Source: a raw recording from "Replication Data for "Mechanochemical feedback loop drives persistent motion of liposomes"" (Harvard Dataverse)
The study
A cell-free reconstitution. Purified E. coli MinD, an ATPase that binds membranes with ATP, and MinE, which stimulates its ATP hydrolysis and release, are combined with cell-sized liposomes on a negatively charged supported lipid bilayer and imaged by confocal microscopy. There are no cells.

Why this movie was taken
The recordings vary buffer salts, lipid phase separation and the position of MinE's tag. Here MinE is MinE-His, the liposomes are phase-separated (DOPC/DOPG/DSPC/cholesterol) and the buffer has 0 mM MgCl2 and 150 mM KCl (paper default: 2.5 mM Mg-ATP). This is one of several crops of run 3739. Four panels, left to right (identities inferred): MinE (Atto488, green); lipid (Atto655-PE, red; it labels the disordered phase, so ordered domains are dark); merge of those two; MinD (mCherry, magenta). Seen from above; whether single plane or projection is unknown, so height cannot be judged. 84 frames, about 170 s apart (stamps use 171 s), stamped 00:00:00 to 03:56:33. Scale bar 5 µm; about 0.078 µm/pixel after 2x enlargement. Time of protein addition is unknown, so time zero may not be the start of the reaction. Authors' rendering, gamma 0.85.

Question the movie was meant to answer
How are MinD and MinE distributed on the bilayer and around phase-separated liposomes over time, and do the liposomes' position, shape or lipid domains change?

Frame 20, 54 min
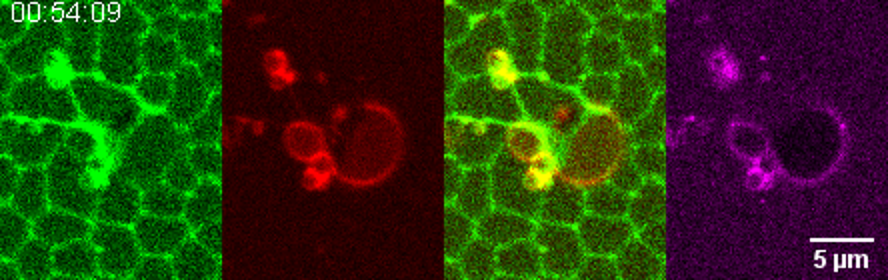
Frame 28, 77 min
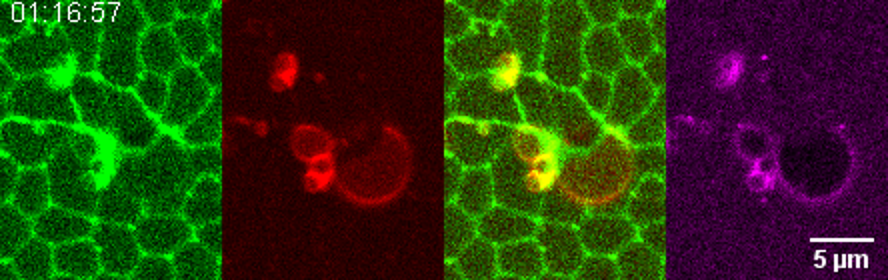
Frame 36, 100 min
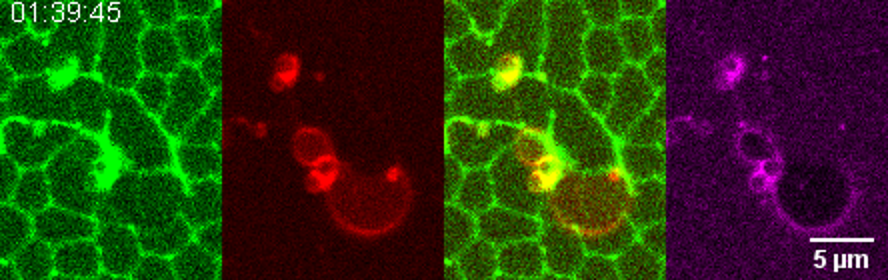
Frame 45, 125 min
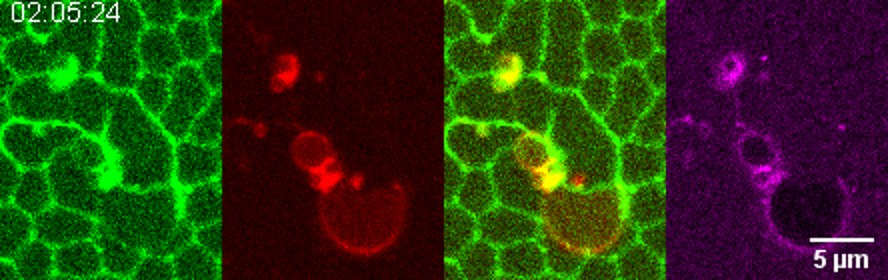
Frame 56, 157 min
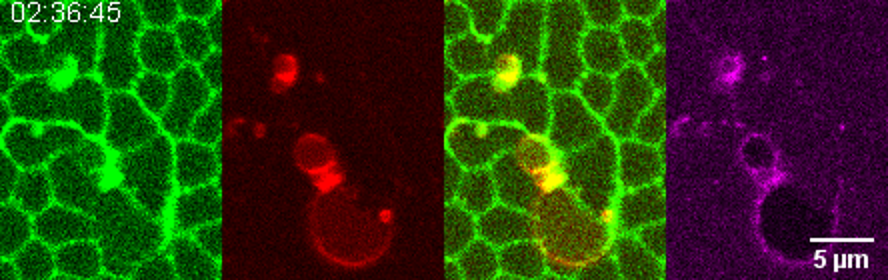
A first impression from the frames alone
The three-body assembly opens like a hinge from a bent cluster to a nearly straight chain. Seen: at 54 min the lines from the vesicle cluster to the two liposomes make roughly a right angle. By about 125 min the three bodies are nearly collinear. They then stay nearly straight while the chain turns, and motion almost ceases by 237 min. The cluster was shifted by roughly 1 µm earlier on, so the pivot is not strictly fixed. Inference: this is not featureless drift. An opening force between the liposomes, a drawn-in contact, or MinE-rich material and tethers filling the angle between them could straighten the chain, which then stops near a mechanical resting position. A steady flow acting on the larger liposome hinged at the cluster would look similar.

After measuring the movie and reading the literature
Motile liposome swings around a nearly fixed contact
A moving artificial vesicle stays in touch with a nearly fixed clump of smaller vesicles and circles it at constant distance, so the three bodies pass through a straight line on the way but do not settle there.

No test of cause was possible: no listed movie lacks ATP or Min proteins. What follows is geometry in one assembly, compared with two others.

The three bodies do go from bent to straight, but not as a hinge that straightens and stops. From 54 min to the end, the arm from the cluster to the larger liposome turns 129 degrees and the arm to the smaller one 10.5. The angle runs from 276 degrees (a bend of 84) through 199 at 125 min and 182 at 157 min, then on to 158 at 237 min, bent the other way. Estimated error is 3-5 degrees. The liposome slows first near 105 min, before the chain is straight, and nearly stops only at the end.

The larger liposome keeps 3.93 +/- 0.07 um from the cluster while moving 7.5 um; the cluster moves 0.73 um. The straight chain is thus one point on an arc around the contact. Against an exactly fixed pivot, separate fits to the two halves of the path differ in centre by about 1.5 um, and the cluster's outline shrinks. Drift is excluded.

Two of the five other movies opened were tracked, both from this run. In 3739-5 a large liposome swings about 123 degrees over frames 10-60 at near-constant distance from a small vesicle, which later moves itself. In Extended-Data-Fig-6 the swing is 121 degrees, but the vesicle moves 2.3 um and the distance varies, so this is a looser parallel. Both turn in the opposite sense to the main movie. After frame 25 the latter liposome moves only 0.62 um while this one moves about 7, which disfavours a uniform flow, although its outline touches the crop edge.

I infer that a motile liposome stuck at one contact must circle it. The dataset title and a later paper point to Min-driven persistent motion. The rim behind the heading is dye-poor, and MinE is about twice as high on the outer rear flank as in front in each third of the record. Directly behind it is not consistently higher (76, 136 and 115 against 103, 113 and 95). MinE could drive, steer or merely follow.

These are rendered, gamma-adjusted views and the focal plane of the main movie is unknown. That affects intensities and the cluster outline, not a displacement of this size. The source paper was not readable and may already show this; the nearest paper opened, PMC12378535, concerns adhesion-driven vesicle motion without this geometry in the passages read. This is a modest, largely expected consequence of known motility.

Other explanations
1. Mutual opening force or elastic straightening resting at 180 deg. For: the angle does open. Against: small arm moves 10 deg; 180 is crossed without stopping. A pinned small liposome could hide a mutual force, and another rest angle is not excluded. 0.06.
2. Flow on a hinged liposome. Against: in frames 25-84 the Extended-Data-Fig-6 liposome moves 0.62 um net while this one moves about 7 um (positions), and the swing has opposite sense in both tracked crops. Weakness: that liposome's fitted circle reaches the crop edge (x 223 of 224) around frames 25-31, and it may be held by other contacts; a local flow is not excluded. 0.05.
3. Pulling, pushing or steering by MinE-rich strands on the outer side. For: MinE is high there and a strand trails. No force test possible; overlaps with the best explanation. 0.12 as main drive.
4. Drift, duplicates or focus change: first two excluded; focus could bias the cluster outline but not move a circle by 7.5 um. Below 0.02.

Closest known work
Nearest opened: PMC12378535 (passages), adhesion-driven GUV motility on supported bilayers, summarising the source's MinDE-driven continuous motion; same idea of adhesion asymmetry, different proteins; no circling round an attached vesicle in the passages read. Left as new relative to it: the contact-centred arc in one Min assembly and two looser parallels.
Source paper (Fu et al. 2023, not in PMC, not opened): same system; could already contain this.
PMC7986748 (passages): MinDE does mechanical work on flat vesicle stacks; deformation and spreading, not circling in the passages read.
PMC12931262 (passages): vesicle motion driven by an encapsulated magnetic particle; different drive.
PMC10807723 (abstract opening only): active-passive colloid assemblies that orbit; same kinematic kind, no vesicles or Min proteins.
PMC6336149 (abstract opening only): model circle swimmers following obstacles.

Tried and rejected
Two-arm hinge and rest at 180 deg. Drift and duplicates. Uniform flow. MinE rear half > front in all frames tested with at least 6 rear samples, but finer sectors show that this comes from the flanks, so a rear-cap claim was dropped. Rim centroid directions in a check include the cluster and were not used. The upper vesicle and, at times, the MinD dot windows in a check take in other objects, so the network shift is the drift test used. Circle fits to the two path halves give centres about 19 px (1.5 um) apart and radii of 64 and 51 px, so the full-path fit alone does not prove a fixed pivot. In the other crops the tracked small-body point is a masked centroid near the contact, not a true centre; in 3739-5 it is off the vesicle at frame 1, and the large circle fits loosely where the domain is dark.

